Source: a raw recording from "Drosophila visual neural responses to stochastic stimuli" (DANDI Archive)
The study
Neurons of the motion-detection circuit were imaged by two-photon microscopy in the optic lobe of living fruit flies viewing visual stimuli. Ion channel expression was altered in single cell types to ask how the timing of excitatory and inhibitory inputs sets the speed tuning of motion detection.

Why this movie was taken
It is one recording of many, collected to compare responses of circuit neurons across genotypes; it was not chosen for what it shows and may be uneventful. Here a female fly carries RNAi against the potassium channel slowpoke in Tm3, an excitatory medulla input to T4 (light-edge motion) cells. Tm3 expresses GCaMP6f, which brightens as calcium rises. One grey fluorescence panel; the label includes "Axons", but no structures are marked. The clip runs 0 to 59.69 s in 195 frames, each averaging 4 raw frames (about 0.31 s, using the stated 13 Hz; the series header says 3 Hz, taken to be an error). It is an excerpt (raw frames 1811-2590 of 11577), already motion-corrected, with 1 px smoothing, fixed contrast and 2x enlargement. Scale, orientation and the stimulus during the clip are not recorded. Stripes or uniform flicker are probably stray stimulus light; black margins or jumps may come from motion correction.

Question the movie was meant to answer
Does calcium fluorescence in these Tm3 neurons change over time during the session, and if so where, when and how fast?

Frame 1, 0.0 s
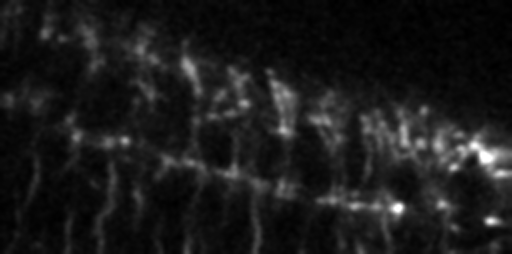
Tm3 neurons are columnar cells of the fly medulla, repeated across the visual map, that depolarise when light increases. From other work, they receive lamina input, largely from L1, in the outer medulla, arborise again in its inner layers, and send axons on to the lobula. Their cholinergic inner-medulla terminals excite T4, which compares Tm3 and Mi1 signals with differently timed inputs to detect moving light edges. Here, RNAi targets slowpoke, the calcium-activated BK potassium channel. Losing this repolarising current could prolong or reshape depolarisation and calcium entry, altering the timing T4 receives. GCaMP6f reports that calcium, filtered by the sensor's own kinetics.

The Tm3 array is cut roughly lengthwise: irregular branched arbors sit in one broad layer, a thin beaded layer of neurites crosses the columns beneath, and fine processes continue beyond it. These could be the outer-medulla arbors with axons heading inward, though orientation is not recorded. Calcium signal already differs among processes, with dim fibres, moderately bright arbors and a few very bright varicosities clustered at one end of the array. Those may hold more calcium, but more sensor or denser packing would look the same. One frame cannot separate rest from response, so this is only the baseline.

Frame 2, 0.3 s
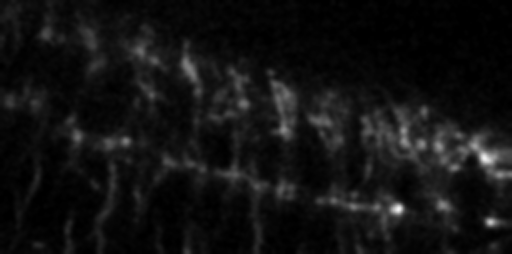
Tm3 calcium signal falls by about a third across the whole array within one 0.3 s step. Outer arbors at both ends, inner-layer beads and the brightest varicosity each lose roughly 28 to 35%, and the faint axons nearly half, so the larger drop at the crowded end mainly reflects its brighter start. If this is calcium, Tm3 cells probably lost excitatory drive together, and pumps and exchangers are removing calcium as the channels close. In other work Tm3 behaves as a band-pass filter whose response decays back to baseline after its peak (PMC7069908).

A shift in focus would dim some branches and brighten others, so the nearly even loss makes it a weak explanation, although some thin neurites change outline slightly. Background light beyond the arbors falls in the same step, by far too little to explain the loss from bright arbors but enough to matter for the axons. With a single step and no stimulus record, this is not yet a response, and it says nothing about the effect of slowpoke loss.

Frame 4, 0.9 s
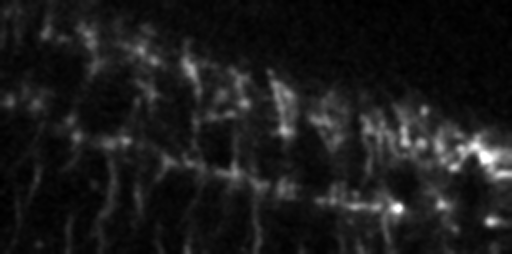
Tm3 calcium signal recovers within one 0.3 s step and then roughly holds. By 0.9 s outer arbors, inner-layer beads, the brightest varicosity and axons are all back within about a tenth of their starting level. The outermost crowded arbors gain most, by about 60%, against 40 to 50% in most other arbors and beads. If this is calcium, these cells probably depolarised together and opened voltage-gated channels in both layers, since one electrically compact neuron would carry the signal to its arbors and terminals alike.

A brief lapse of shared drive is now the likelier reading of the dip. Background light beyond the array also returns, so the stimulus itself may have dimmed and brightened. A side branch and a thin neurite linking an outer arbor to the beaded layer become more distinct, which neurites cannot do by growing. Calcium refilling dim processes could reveal them, and a slight focal shift may add, but it cannot easily produce so uniform a fall and return.

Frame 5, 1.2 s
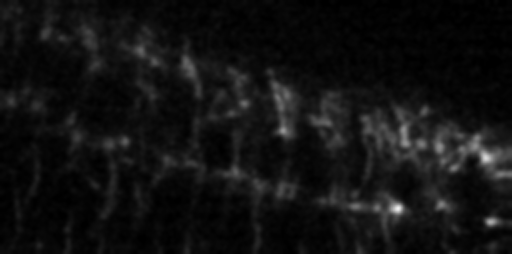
Tm3 signal drops across the whole array within 0.3 s, a fall as broad as the first dip. Outer arbors, inner-layer beads and the axons beyond all dim at both ends of the array, by about 25 to 45%. The outermost crowded arbors lose about 40% and the brightest inner-layer varicosity only about a quarter. If this is calcium, many Tm3 cells probably lost excitatory drive together, as a wide-field light decrement would cause. Their calcium channels would close while pumps and exchangers cleared calcium from arbors and terminals alike, briefly reducing release onto T4.

Most arbors and varicosities keep their positions and relative brightness, so movement explains little of the loss, although some fine outlines change. Background light beyond the array falls too, by much less than the arbors lose. This second fall strengthens the case for a shared, fluctuating input, but two dips without a stimulus record do not establish one.

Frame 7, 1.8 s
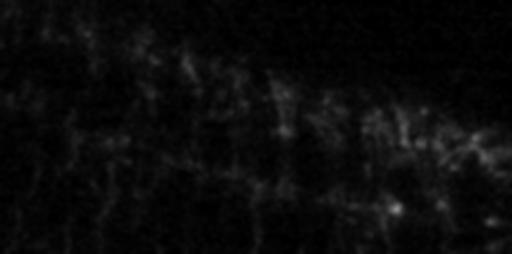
Calcium in the Tm3 array keeps falling for about 0.6 s more, so the drop at 1.2 s was the start of a sustained decline and not another brief dip. Outer arbors, inner-layer varicosities and axons dim together by 1.5 s and again by 1.8 s, when most hold 30 to 45% of their 0.9 s signal. This probably means that excitatory drive fell or inhibition rose across many columns, leaving pumps and exchangers to remove calcium faster than it enters. A gradual decay suits clearance plus GCaMP6f unbinding better than a single step in stray light.

Much of the inner beaded layer fades close to background while several outer arbors stay visible, mainly because the beads started dimmer: the two layers lose nearly the same fraction. The outermost crowded arbors fall furthest and the brightest inner-layer varicosity less, so clearance may differ locally. The main arbors stay in place, and their softer fine outlines are expected from the weaker signal. Without a control, the decay cannot be tied to slowpoke knockdown.

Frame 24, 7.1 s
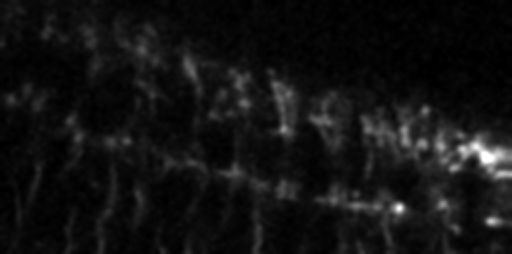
Tm3 calcium falls to a low level, stays there for seconds, then climbs in two stages across the array. Signal levels off by about 4 s and remains low through 5.9 s. GCaMP6f unbinds calcium within hundreds of milliseconds, so the trough probably reflects persistently weak drive rather than slow sensor decay.

Between 5.9 and 6.2 s outer arbors, inner-layer varicosities and axons all rise in the same step, with the outermost crowded arbors gaining most. The array then holds at roughly a quarter to a third of its earlier high level until 6.8 s. By 7.1 s a second, steeper step brightens every compartment beyond its 1.8 s level. Renewed depolarisation probably reopened calcium channels along whole neurons, weakly at first, which would raise transmitter release onto T4. The larger early gain at the crowded end could mean stronger drive to those columns, or that they respond more strongly.

The tissue outside the arbors gains very little, which argues against added stray light. The same branches brighten in place, so a return to focus can contribute only slightly.

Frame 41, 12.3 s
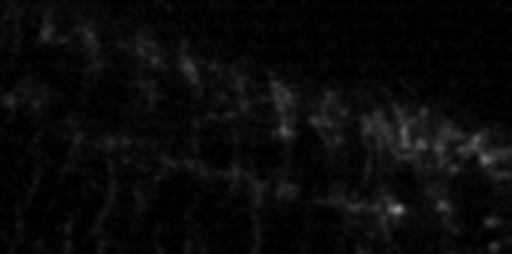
Tm3 neurons hold high calcium for several seconds, then lose it across the array in under a second. Signal in outer arbors, inner-layer varicosities and axons peaks by 7.4 s, wavers through 9.2 s, sags by about a third from 9.5 to 10.2 s, and recovers almost fully by 11.1 to 11.4 s. By 12.3 s all these compartments have dimmed sharply. The outermost crowded arbors keep only about 30% of their 11.4 s signal, the brightest inner-layer varicosity over 40%, while inner-layer beads and axons fade close to background.

Tm3 responds transiently to a light step in other work (PMC7069908), so this plateau probably reflects repeated or fluctuating drive, with the sag marking a lapse. The collapse suggests that excitation stopped or inhibition arrived in many columns together, closing calcium channels while pumps and exchangers cleared the rest. Release onto T4 would then fall.

The same arbors brighten and dim in place, so refocusing explains little, though slight axial motion remains possible. Slowpoke loss could prolong such plateaus, but that needs control flies.

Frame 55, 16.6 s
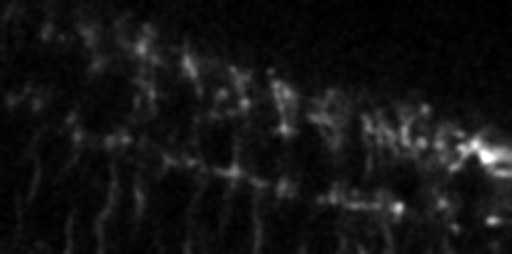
Tm3 neurons sit in a second long calcium trough, then load calcium abruptly across the array. The collapse at 12.3 s was only the fast phase of the loss, because outer arbors, inner-layer varicosities and axons fade more slowly until about 14 s and then stay nearly flat to 16.0 s. That tail outlasts GCaMP6f unbinding, so it probably reflects slow clearance of residual calcium or gradually weakening tonic drive.

Between 16.0 and 16.6 s all compartments brighten two- to four-fold, most strongly the crowded arbors. Such a rapid, shared rise suggests that many columns received excitation together, opening calcium channels along whole neurons and probably increasing release onto T4. Tissue outside the array brightens by only a small fraction of this and the main arbors stay in place, so neither stray light nor refocusing easily explains it.

Rises near 6 and 16 s, and falls near 1 and 12 s, hint at a cycle of about 10 s, perhaps set by stimulus epochs. Two cycles cannot prove this, or show what slowpoke loss contributes.

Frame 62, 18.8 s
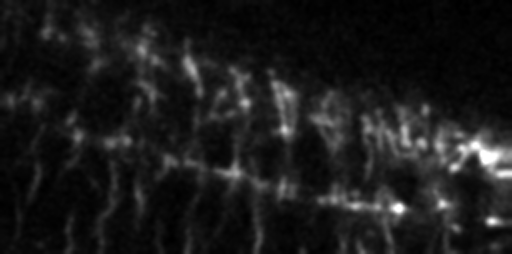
Tm3 neurons keep high calcium after the abrupt loading at 16.6 s, but the plateau fluctuates. Outer arbors, inner-layer varicosities and axons brighten a little more by 17.2 s, sag together at 17.8 to 18.2 s, then recover within about 0.6 s. By 18.8 s the inner-layer beads and the brightest inner-layer varicosity exceed their 16.6 s level by about 50 to 70%, while the outer arbors have gained about 35 to 45%, with saturation hiding part of the gain at the crowded end.

The sag stays far above the preceding trough, so Tm3 cells probably lost part of their depolarising drive briefly and then regained it, with release onto T4 dipping likewise. The inner layer may gain more because its terminals hold denser calcium channels or load calcium more slowly, though both are guesses.

The earlier plateau also sagged, but later after its rise, so the roughly 10 s cycle may not repeat in detail. Main arbors stay in place and the gain is shared, so slight refocusing can contribute little.

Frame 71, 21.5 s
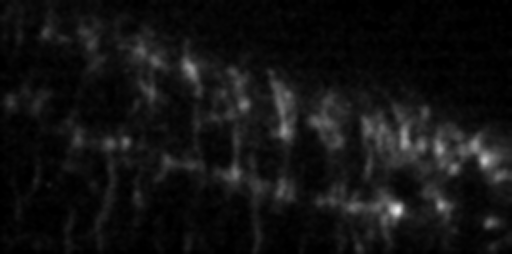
Tm3 neurons hold high calcium for about two and a half more seconds, then begin to lose it between 21.2 and 21.5 s. On the plateau, outer arbors, inner-layer varicosities and axons dip slightly near 20.3 s and partly recover, so excitatory drive probably wavered without ending. The outermost crowded arbors settle somewhat lower from 20.0 s, while the brightest inner-layer varicosity climbs until 21.2 s. By 21.5 s the brightest crowded cluster has lost nearly half of its intensity and many axons have faded, whereas outer arbors in the middle and at the sparse end lose about a quarter. Weaker drive would let channels close and clearance dominate, reducing release onto T4.

This third major fall follows those near 1 and 12 s by roughly the expected interval, and both plateaus last about 5 s, which strengthens the case for a cycle of about 10 s.

Fine neurites and loops soften slightly in the same step, so a small brain movement may exaggerate the loss, though it cannot account for dimming in every compartment.

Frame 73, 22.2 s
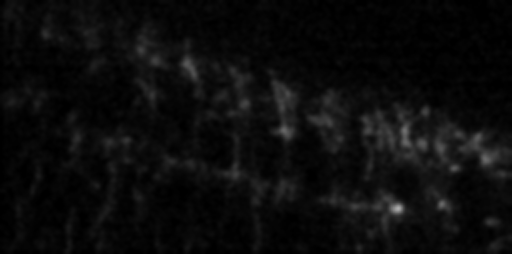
Tm3 neurons continue losing calcium in both 0.3 s steps, so the fall that began by 21.5 s is array-wide. By 21.8 s outer arbors at both ends, inner-layer beads and the brightest varicosity lose a further 25 to 35%. The loss slows to about 10 to 25% by 22.2 s, again in every compartment, although some individual sparse-end arbors change little. Depolarising drive has probably fallen across many columns, leaving extrusion and GCaMP6f unbinding to set the decay, and release onto T4 probably falls with it. Because all compartments fall in the same steps, staggered light across the columns is not needed; the outermost crowded arbors fade furthest and the brightest inner-layer varicosity more slowly, which could mean that compartments clear calcium at different rates.

Thin branches among the crowded arbors stay resolved, some more crisply than at 21.5 s, while the signal falls. Defocus alone therefore explains this decline poorly, which weakens my last caution, although small outline changes still allow some axial movement.

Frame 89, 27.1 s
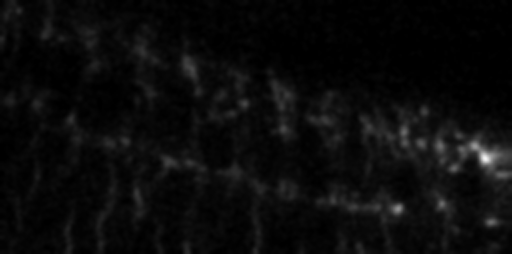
Tm3 neurons finish clearing calcium, sit in a third trough, then make a weak and brief partial recovery. Outer arbors, inner-layer varicosities and axons fade until about 24.6 s and stay low through 25.5 s. By 26.2 s the outermost crowded arbors brighten, with the rest of the array following clearly by 26.5 s. The signal then holds at roughly a quarter to a third of its former high level, and by 27.1 s outer arbors have slipped back slightly, those at the sparse end by about a quarter. Renewed excitation has probably reopened some calcium channels, too weakly or briefly for entry to far outpace extrusion.

Rises near 6, 16 and 26 s now make a cycle of about 10 s quite likely, and a periodic stimulus is the simplest cause, though an internal rhythm is not excluded. The crowded end also gained most near 6 s, which paused at a similar partial level, so those columns may receive stronger or slightly earlier drive, or respond more strongly.

The recovery is uneven: the outermost crowded arbors far exceed their 22.2 s level, but the brightest inner-layer varicosity does not. Lower background light at 27.1 s helps the beads and axons look sharper.

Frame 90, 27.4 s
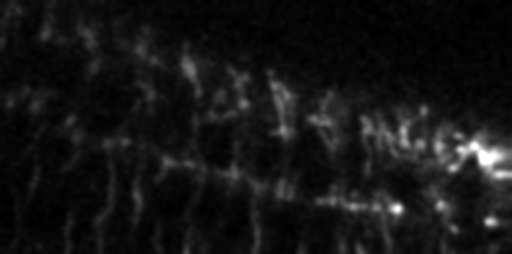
Tm3 neurons load calcium steeply in this 0.3 s step, turning the weak recovery into an array-wide upstroke. Outer arbors at the crowded end, in the middle and at the sparse end all roughly double, or slightly more, as does the brightest inner-layer varicosity; sparse-end inner beads gain about two-thirds and axons about 40%. The brightest outer arbors at the crowded end saturate the display, which hides their true peak. Depolarisation has probably opened many calcium channels across the columns at once, outpacing extrusion and raising release onto T4. The lag of the brightest inner-layer varicosity noted at 27.1 s was brief, because it now rises too.

The crowded end looks most dramatic largely because it was already brightest: similar fractional gains suggest shared drive acting on denser or more sensor-rich processes. Middle arbors resolve into distinct branches, as expected when dim processes fill with signal, though a slight focal shift may add. Background light beyond the array also returns in this step, by far less than the arbors gain. BK channels would normally oppose such depolarisation, but their loss cannot be judged here.

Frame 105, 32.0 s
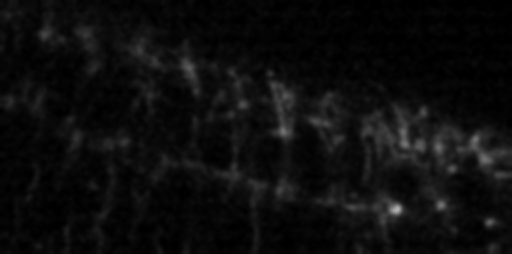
Tm3 neurons hold a third calcium plateau for about 4 s, then lose it across the array between 31.4 and 32.0 s. After a brief dip at 27.7 s, sparse-end arbors, inner-layer beads and axons reach their high level by 28.0 to 28.3 s, a little after the crowded arbors that had peaked at once. The plateau wavers until 30.2 s, then sags by about a quarter at 30.5 to 30.8 s in outer arbors at both ends, inner beads and axons alike. By 31.4 s most of the array has recovered, so a brief lapse in shared drive fits better than adaptation or calcium-channel inactivation, though display saturation hides the crowded arbors' full size.

By 32.0 s the outermost crowded arbors have lost about two-thirds of their signal and the other arbors, beads and axons about half. Excitation has probably ended in many columns together, so extrusion outpaces entry and release onto T4 falls. Falls near 1, 12, 21 and 32 s now strongly support the roughly 10 s cycle, probably set by the stimulus. Main branches stay in place and remain resolved, so defocus is unlikely to explain the collapse.

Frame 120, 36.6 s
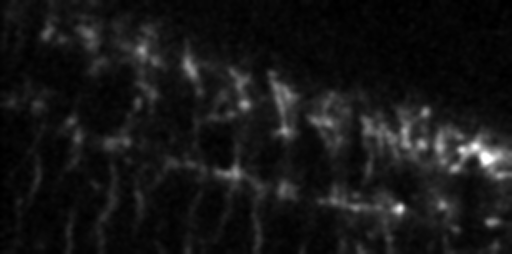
Tm3 neurons clear calcium through a fourth trough, then reload it across the array within 0.9 s. Outer arbors, inner-layer varicosities and axons dim quickly to 33.5 s and change little from about 34 s to a minimum at 35.7 s, as expected if drive has ended and extrusion empties the remaining calcium. By 36.6 s all three compartments exceed their 32.0 s signal in most columns, and the outermost crowded arbors saturate the display. Renewed excitation has probably opened calcium channels along whole neurons, increasing release onto T4.

Rises near 6, 16, 26 and 36 s make a periodic stimulus the most likely driver. A second slowpoke-RNAi fly, recorded at the same point of the session, falls and rises in step with this one, which an internal rhythm would not predict. Sparse-end arbors complete this upstroke along with the crowded end, so my idea that the crowded columns consistently receive light earlier looks weaker. Their larger gain may reflect stronger drive or more sensor. Finer branches reappear in the same places, so refocusing can explain only part of the rise.

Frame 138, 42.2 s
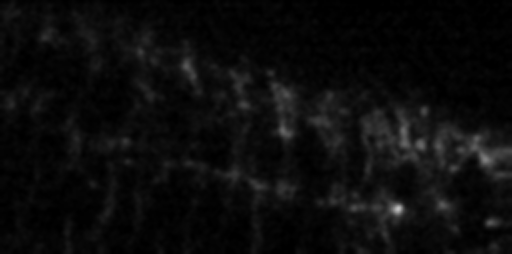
Tm3 neurons sustain a fourth calcium plateau for nearly 5 s, then lose it across the array between 41.5 and 42.2 s. The initial upstroke first relapses: by 36.9 to 37.2 s outer arbors, inner-layer beads and axons lose about a quarter, and by 37.5 s most regain it. Signal then builds in wavering steps to a peak near 40.3 to 40.6 s. The brightest inner-layer varicosity climbs to about half again its 36.6 s level and the other inner beads by a similar amount, while outer arbors gain about 20 to 30%. Calcium entry is probably outpacing extrusion slowly under repeated drive. By 42.2 s the outermost crowded arbors have collapsed, and inner beads and axons have faded, while some middle arbors keep more signal. Excitation has probably ended in many columns together, so clearance dominates and release onto T4 falls.

The early relapse and late peak differ from the third plateau, which sagged near its end, so variable drive fits better than a fixed adaptation. This fall keeps the roughly 10 s cycle, with high and low phases of about 5 s each. Branches remain in place as they dim, so lateral movement does not explain the loss.

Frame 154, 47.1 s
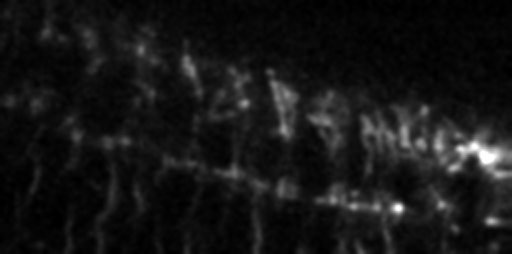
Tm3 neurons empty their calcium through a fifth trough, then reload across the array mostly within the last 0.9 s. The clearance has two phases: outer arbors, inner-layer varicosities and axons lose most of their signal by 43.1 s, then fade slowly to a minimum near 45.5 s. The brightest inner-layer varicosity, still the brightest structure at 42.2 s, stays above the outermost crowded arbors until late in the trough and drops to about their level only near its minimum. It may clear calcium more slowly, or those arbors may keep a higher baseline.

By 46.2 s weak recovery appears in the outermost crowded arbors and also in sparse-end inner beads and several axons, so the first signs of excitation are not confined to the crowded columns. This further weakens my idea that light reaches those columns first, although they climb fastest afterwards. By 47.1 s calcium entry has overtaken extrusion throughout, probably raising release onto T4, and the outermost crowded arbors saturate the display. This fifth rise keeps the roughly 10 s cycle, strengthening the case for periodic drive. Branches brighten in place, so refocusing can add little.

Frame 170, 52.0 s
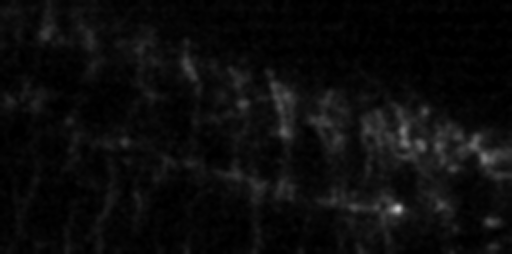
Tm3 neurons hold a fifth calcium plateau for more than 4 s, then lose it across the array between 51.4 and 52.0 s. After a slight dip at 47.4 to 47.7 s, outer arbors, inner-layer beads and axons build in wavering steps to a peak near 50.5 s, so calcium entry probably keeps ahead of extrusion under fluctuating drive. At 51.1 s the whole array dips, sparse-end arbors, inner beads and axons by about a third and the crowded arbors by about a quarter. Most arbors then regain much of the loss by 51.4 s, so this was a brief lapse and not the start of the collapse. By 52.0 s the outermost crowded arbors have lost about two-thirds of their signal and most other compartments about half, as excitation probably ends, channels close and release onto T4 falls.

The brightest inner-layer varicosity again outlasts the crowded outer arbors, which suggests slower calcium clearance there; lower sensor saturation or different local calcium entry could also explain the difference. Branches stay resolved in place, so defocus cannot explain the collapse. A sixth fall, about 10 s after the last, fits periodic stimulation, but the effect of slowpoke knockdown still needs control flies.

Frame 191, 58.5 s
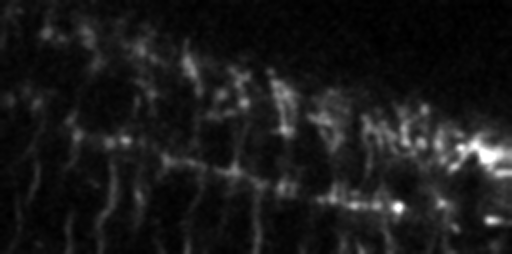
Tm3 neurons clear their calcium through a sixth trough, respond with a short pulse, then reload in steps. Outer arbors, inner-layer varicosities and axons lose most of their signal by 52.9 s and fade more slowly to 55.4 s. At 56.3 s calcium jumps across the array, in proportion most at the sparse end and in the axons, but by 56.9 s outer arbors have fallen back close to the trough. From 57.2 s it rises again, and by 57.5 s the crowded and middle arbors have roughly tripled from that low. The array then pauses until 58.2 s. By 58.5 s all compartments have risen steeply, and the outermost crowded arbors and brightest inner-layer varicosity saturate the display.

A brief excitation probably opened channels and lapsed before stronger, repeated drive raised calcium and release onto T4. The sixth rise starts on the roughly 10 s schedule, but its late upstroke suggests a periodic envelope with variable drive inside it. The pulse favours the sparse end and the later steps the crowded end, so columns may receive different parts of the stimulus. Branches brighten in place, so refocusing adds little. The repeated saturation shows no obvious rundown; slowpoke's role remains untested.

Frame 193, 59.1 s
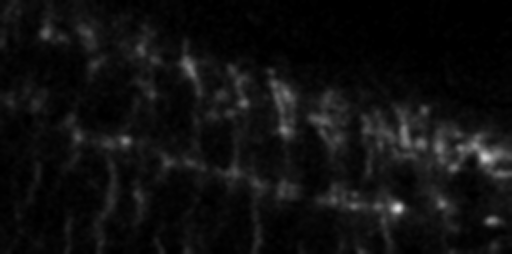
Tm3 neurons lose much of the calcium they had just loaded, so the steep rise at 58.5 s was probably a brief peak rather than the start of a steady plateau. The outermost crowded arbors dim in both 0.3 s steps and drop out of saturation. Middle arbors and inner-layer varicosities dim modestly by 58.8 s, while the sparse-end outer arbors hold; all of them then lose about 20 to 35% by 59.1 s. The brightest inner-layer varicosity stays near saturation at 58.8 s and fades clearly only at 59.1 s, though saturation could hide an earlier loss.

Excitatory drive has probably weakened, first in the crowded columns and then across the array, letting extrusion outpace entry and lowering release onto T4. Background light beyond the array dims in the second step too, so a stimulus decrement is plausible. The fall comes about 2.5 s before the roughly 10 s cycle predicts one, and most compartments still hold clear signal, so a sag within the high phase, like those near 10 and 18 s, seems likelier than its end. Fine branches soften only slightly, so movement can exaggerate the loss but not cause it.

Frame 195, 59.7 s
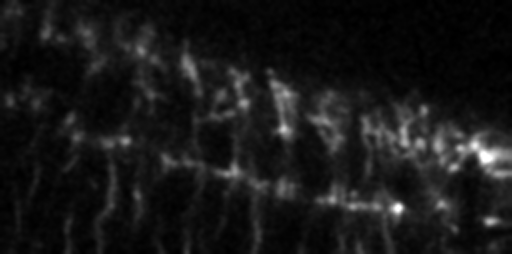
Tm3 neurons regain calcium within 0.6 s, which supports reading the 58.8 to 59.1 s drop as a sag within the high phase and not its end. By 59.4 s every compartment rises, the outermost crowded arbors by nearly 60%, reaching display saturation, and the sparse-end arbors by about a quarter. By 59.7 s the sparse-end arbors gain a further quarter and the inner beads rise again, while the crowded arbors add little. Excitatory drive has probably returned, so calcium entry again outpaces extrusion and release onto T4 rises.

The crowded end thus nears its peak about one 0.3 s step sooner, although both ends start together. It also gained most near 6 and 26 s, whereas the sparse end responded more strongly near 56 s, so a variable stimulus pattern fits better than a fixed delay. Branches brighten in place, so refocusing adds little.

The clip ends in a sixth high phase of a roughly 10 s cycle with faster fluctuations inside it. A second slowpoke-RNAi fly at the same point of the session shows nearly the same rises and falls, so the stimulus very probably sets the cycle. What was shown, and slowpoke's role, remain unknown without the stimulus record and unmanipulated flies.

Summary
Tm3 neurons carry light-increase signals from the outer medulla through inner-layer terminals onto T4, with axons continuing to the lobula. Depolarisation opens calcium channels, extrusion removes the calcium, and GCaMP6f reports the balance. Here calcium alternates between high and low phases across outer arbors, inner-layer varicosities and axons. It falls from about 1.2 s, then near 12, 21, 32, 42 and 52 s, and rises near 6, 16, 26, 36, 46 and 56 s. The cycle is about 10.1 s, with each phase lasting about 5 s. The rises near 6, 26 and 56 s come in steps, the last beginning with a brief pulse that falls back. Faster, array-wide sags of about a quarter to a third interrupt the high phases, near 10, 18, 30.7, 37, 51 and 59 s. Falls are fast for about 1 s, then slower for a few seconds. A second slowpoke-RNAi fly at the same point of the session follows the same time course, so the stimulus very probably drives the cycle. Release onto T4 probably follows, but was not measured. The same branches brighten and dim in place, with no rundown across cycles.

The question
Mostly answered. Fluorescence changes repeatedly in all three visible compartments, by about three- to four-fold in arbors and varicosities between troughs and plateaus, with the largest changes in the outermost crowded arbors. The high states at 0.0 and 59.7 s contrast with the falling, dimmer states at 22.2 and 42.2 s; the deepest troughs come a few seconds later. Main rises take about 0.6 to 1 s, though stepped ones take up to about 2 s; falls decay with a time constant of about 0.6 to 0.8 s. Background light outside the array flickers during high phases, probably stray stimulus light, but far too weakly to explain the arbors. Little lateral motion and nearly proportional changes across the array make calcium the likeliest cause. Saturation hides peaks, and frame averaging hides faster kinetics. Stimulus locking is well supported by the second fly, whose trace correlates at about 0.97 over 32 s with no lag, but the stimulus itself is not recorded. Slowpoke's effect cannot be judged without unmanipulated flies.

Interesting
1. The brightest inner-layer varicosity falls more slowly than the outermost crowded arbors, keeping about a third of its signal 0.9 s into a fall against about a sixth, and it often keeps climbing during plateaus. Terminals might clear calcium more slowly, or sensor level and display saturation could differ. Confidence is moderate for the timing, low for the cause. Test by imaging both compartments of single Tm3 cells unsaturated, with a calcium-insensitive red marker.

2. After each fast fall, a small signal, about 5% after 2.5 s, declines for another second or more, longer than GCaMP6f unbinding should take. Residual calcium or fading tonic drive could cause this, and slowpoke loss might prolong it. I am fairly sure of the tail, not its cause. Test with single light steps, voltage imaging, and matched control-RNAi flies.

3. The crowded end gains most early in some rises (near 6, 26 and 59 s), but the sparse end and axons respond more strongly in the pulse at 56.3 s. Columns may see different parts of a changing pattern, or differ in excitability. Confidence is moderate for the pattern, low for the cause. Test by mapping receptive fields, then comparing uniform flashes with the logged stimulus.

